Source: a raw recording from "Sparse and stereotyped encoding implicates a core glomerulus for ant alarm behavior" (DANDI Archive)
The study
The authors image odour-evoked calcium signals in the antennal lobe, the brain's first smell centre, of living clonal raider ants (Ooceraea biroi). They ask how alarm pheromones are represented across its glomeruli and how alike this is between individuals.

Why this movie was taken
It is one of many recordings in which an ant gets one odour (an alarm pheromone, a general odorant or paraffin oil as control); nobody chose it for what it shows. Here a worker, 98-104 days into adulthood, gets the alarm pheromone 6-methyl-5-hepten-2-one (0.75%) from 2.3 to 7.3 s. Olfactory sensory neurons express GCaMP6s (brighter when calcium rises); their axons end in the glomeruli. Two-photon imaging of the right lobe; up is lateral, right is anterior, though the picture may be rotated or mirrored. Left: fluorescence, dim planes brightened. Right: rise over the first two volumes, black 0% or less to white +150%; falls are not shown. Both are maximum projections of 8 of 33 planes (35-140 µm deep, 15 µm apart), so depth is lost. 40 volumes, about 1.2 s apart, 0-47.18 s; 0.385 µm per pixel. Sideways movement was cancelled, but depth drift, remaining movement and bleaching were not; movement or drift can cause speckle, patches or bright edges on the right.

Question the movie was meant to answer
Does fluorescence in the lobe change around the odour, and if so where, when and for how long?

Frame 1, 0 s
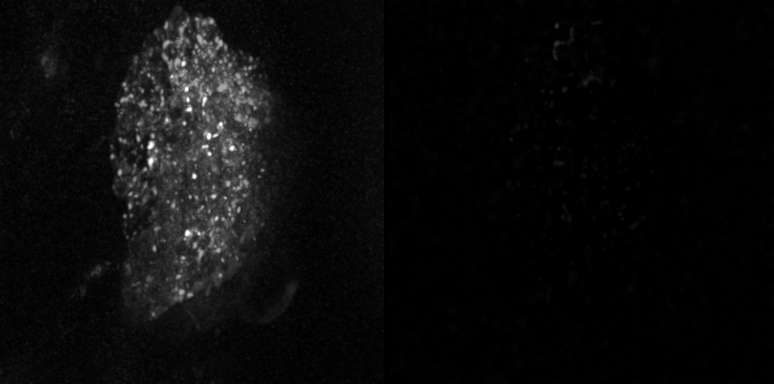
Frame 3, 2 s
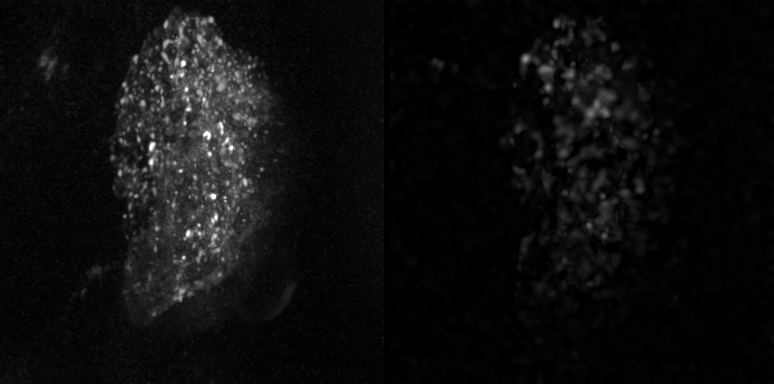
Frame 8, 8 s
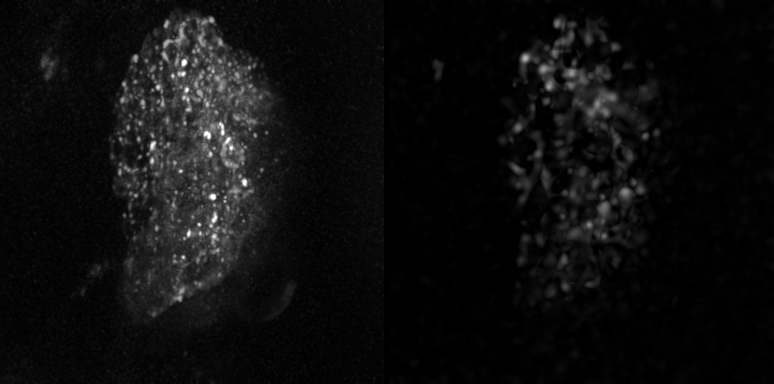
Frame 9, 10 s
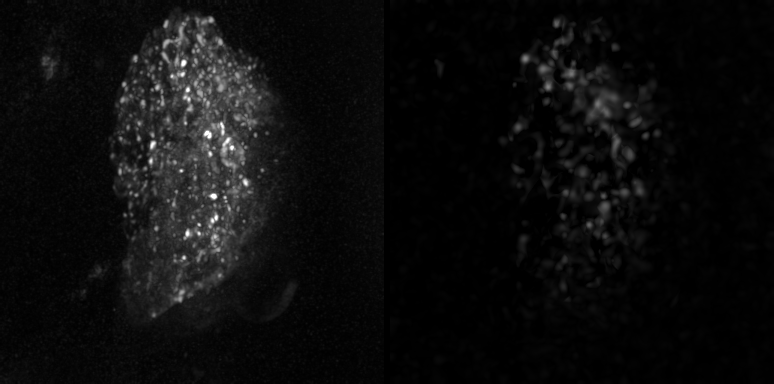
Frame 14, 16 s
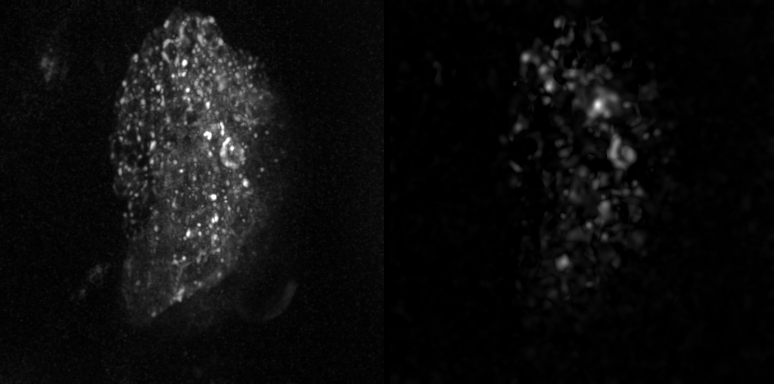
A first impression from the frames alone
The responding glomerulus brightens only late in the odour and does most of its rise after offset. Seen: the rise becomes clear at about 7-8 s, around 5 s after onset, passes half its plateau near 11 s and is still climbing at 16 s, almost 9 s after offset. The notes report the same half-rise time in two steadier recordings of this ant. Known: insect olfactory receptor channels usually open within a fraction of a second of odour contact. Inference: delivery or accumulation may be slow, the receptor may have low affinity, the odour may be converted to an active product, release from inhibition may occur at offset, or excitability at the terminals may change slowly. The delay and the persistence could have different causes.

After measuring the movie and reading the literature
Glomerulus's late rise shared by another odour
A ring-shaped odour-processing unit in an ant's brain does brighten several seconds after the logged start of an alarm odour, but the one clear unit answering a different odour in another ant is just as late, so the delay may well come from how the odour reaches the antenna, which could not be tested directly.

What could not be tested comes first: there is no odour trace at the antenna, no paraffin movie, no second pulse length and no single-plane data. The cause of the delay is therefore inferred.

What is seen is firm. In the main movie a ring-shaped glomerulus is flat through about 6 s, starts to brighten near the end of the nominal odour, passes half its later level at 10.3 s and is still rising at 16 s; 9-18% of the plateau is reached by 7.3 s. The surround does not follow, the ring's puncta stay in place and the tissue view is stable from frame 3 to 14. The rise repeats in 2 of 2 other recordings of this ant and in 1 of 2 other ants, the last being too unstable to time.

Is the lateness a property of this glomerulus? The first reader said a shared latency would refute that. In the one propionic-acid movie, from a different ant, the one clearly outlined glomerulus starts at 6.2 s (interval 5.4-6.8), against 5.8 s (4.9-6.6) for the main ring, and passes half at 10.9 s. It stays raised when the tissue later slips back towards its starting position. The laboratory's following paper, reusing this dataset, treats frames 1-5 as baseline 'before calcium responses were typically detected' and frames 9-14 as the peak. A preparation-wide lag, most simply slow delivery, is thus the best reading, at about 0.65. It rests on one other odour and one glomerulus.

Several measurements go against it. Five of 92 tiles in the propionic-acid movie rise early; two patches I followed lose their signal when the tissue returns, which suggests movement, but not all were checked. In the repeat, a second patch steps up at frames 3-4; it is absent from the other two recordings and ends abruptly, but a fast response is not excluded. At 12%, the dF/F panel shows a weak ring signal from frame 4, absent from the fluorescence panel. Either could mean the odour arrived early. Dose was compared in one movie with overlapping intervals and decides little.

Could processing produce the late rise? Maximum projection of 8 of 33 planes could hide an early rise in a dim plane in the left panel; the dF/F panel takes the largest plane and shows none at 0.75%, yet a weak one at 12%. Unsampled planes cannot be judged. Sampling at 1.2 s blurs onset by about a volume. Neither would create the sustained ring in both panels and three recordings.

The persistence stays unexplained; lingering odour or sustained terminal calcium are possible. The delay itself is ordinary for this preparation.

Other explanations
(a) Low affinity, slow accumulation or conversion in this glomerulus: about 0.15. The early weak component at 12% fits it; the late propionic-acid glomerulus and lack of clear onset advance with dose do not. (b) Offset-locked release from inhibition: about 0.08. Fitted onset precedes 7.3 s in main and the repeat (upper limits 6.6 s), with no dip, but the 12% interval (5.7-7.7) and its steep jump at frame 9 allow an offset component. (c) Depth drift or bleaching: about 0.03 for the ring; stable view, flat surround, repeats. (d) Spontaneous slow activity: about 0.03; same place and time in three recordings. (e) Other or mixed: the remainder. Evidence that odour may arrive early: in the repeat a second patch (x 240, y 208) steps up at frames 3-4 to about 1.17, with 19-23% dF/F, and lasts to frame 14. It has no comparable step in the main or 12% movie, and it drops in one volume at frame 15 when image similarity falls from 0.93 to 0.89. Depth shift or airflow is my inference; a fast odour response, which would refute the delivery delay, is not excluded.

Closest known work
PMC11265976 (opened), the nearest: same lab, indicator and odour protocol; its analysis windows assume responses after frame 5 with a peak in frames 9-14, as here. Left over: ring-by-ring onset numbers, and the long plateau for this odour. Latency and its cause are not discussed in the passages read. PMC6890726 (opened): stimulus onset/offset timescales depend on odorant but typically not concentration; cited range 30 ms to 1 s, shorter than here. PMC6581506 (opened): fly receptor-axon calcium sustained through a 2 min stimulus; there the stimulus continues. PMC5960692 (opened): post-stimulus calcium in fly receptor axons, with a pattern unlike the odour pattern; here the same ring persists. PMC2841603 (not opened): ant antennal-lobe imaging in another species. PMC13733831 (opened, only 2,027 characters, no match): spontaneous activity in developing ant sensory neurons.

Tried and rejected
First two volumes as baseline for onset: rejected, because tissue shifts around frames 2-3 (propionic acid, both other ants) make a false jump at odour onset; frames 4-6 used. This choice is itself blind to anything that steps up by frame 4. Census of lobe tiles for early rise (frames 5-7 over 3-4): 0 of 103 main, 0 of 103 repeat, 1 of 104 at 12%, 0 of 104 and 1 of 102 in the other ants, 5 of 92 with propionic acid; it misses steps at frames 3-4, such as the repeat's second patch. Second propionic-acid spot (176,125): too erratic to use. Normalised curve for the second patch in a check: meaningless, its plateau is about zero. Timing rec_16001670: rejected, local shifts to 2.2 px. My earlier statements that dose shows no effect and that 12% has no early component were too strong and are withdrawn.

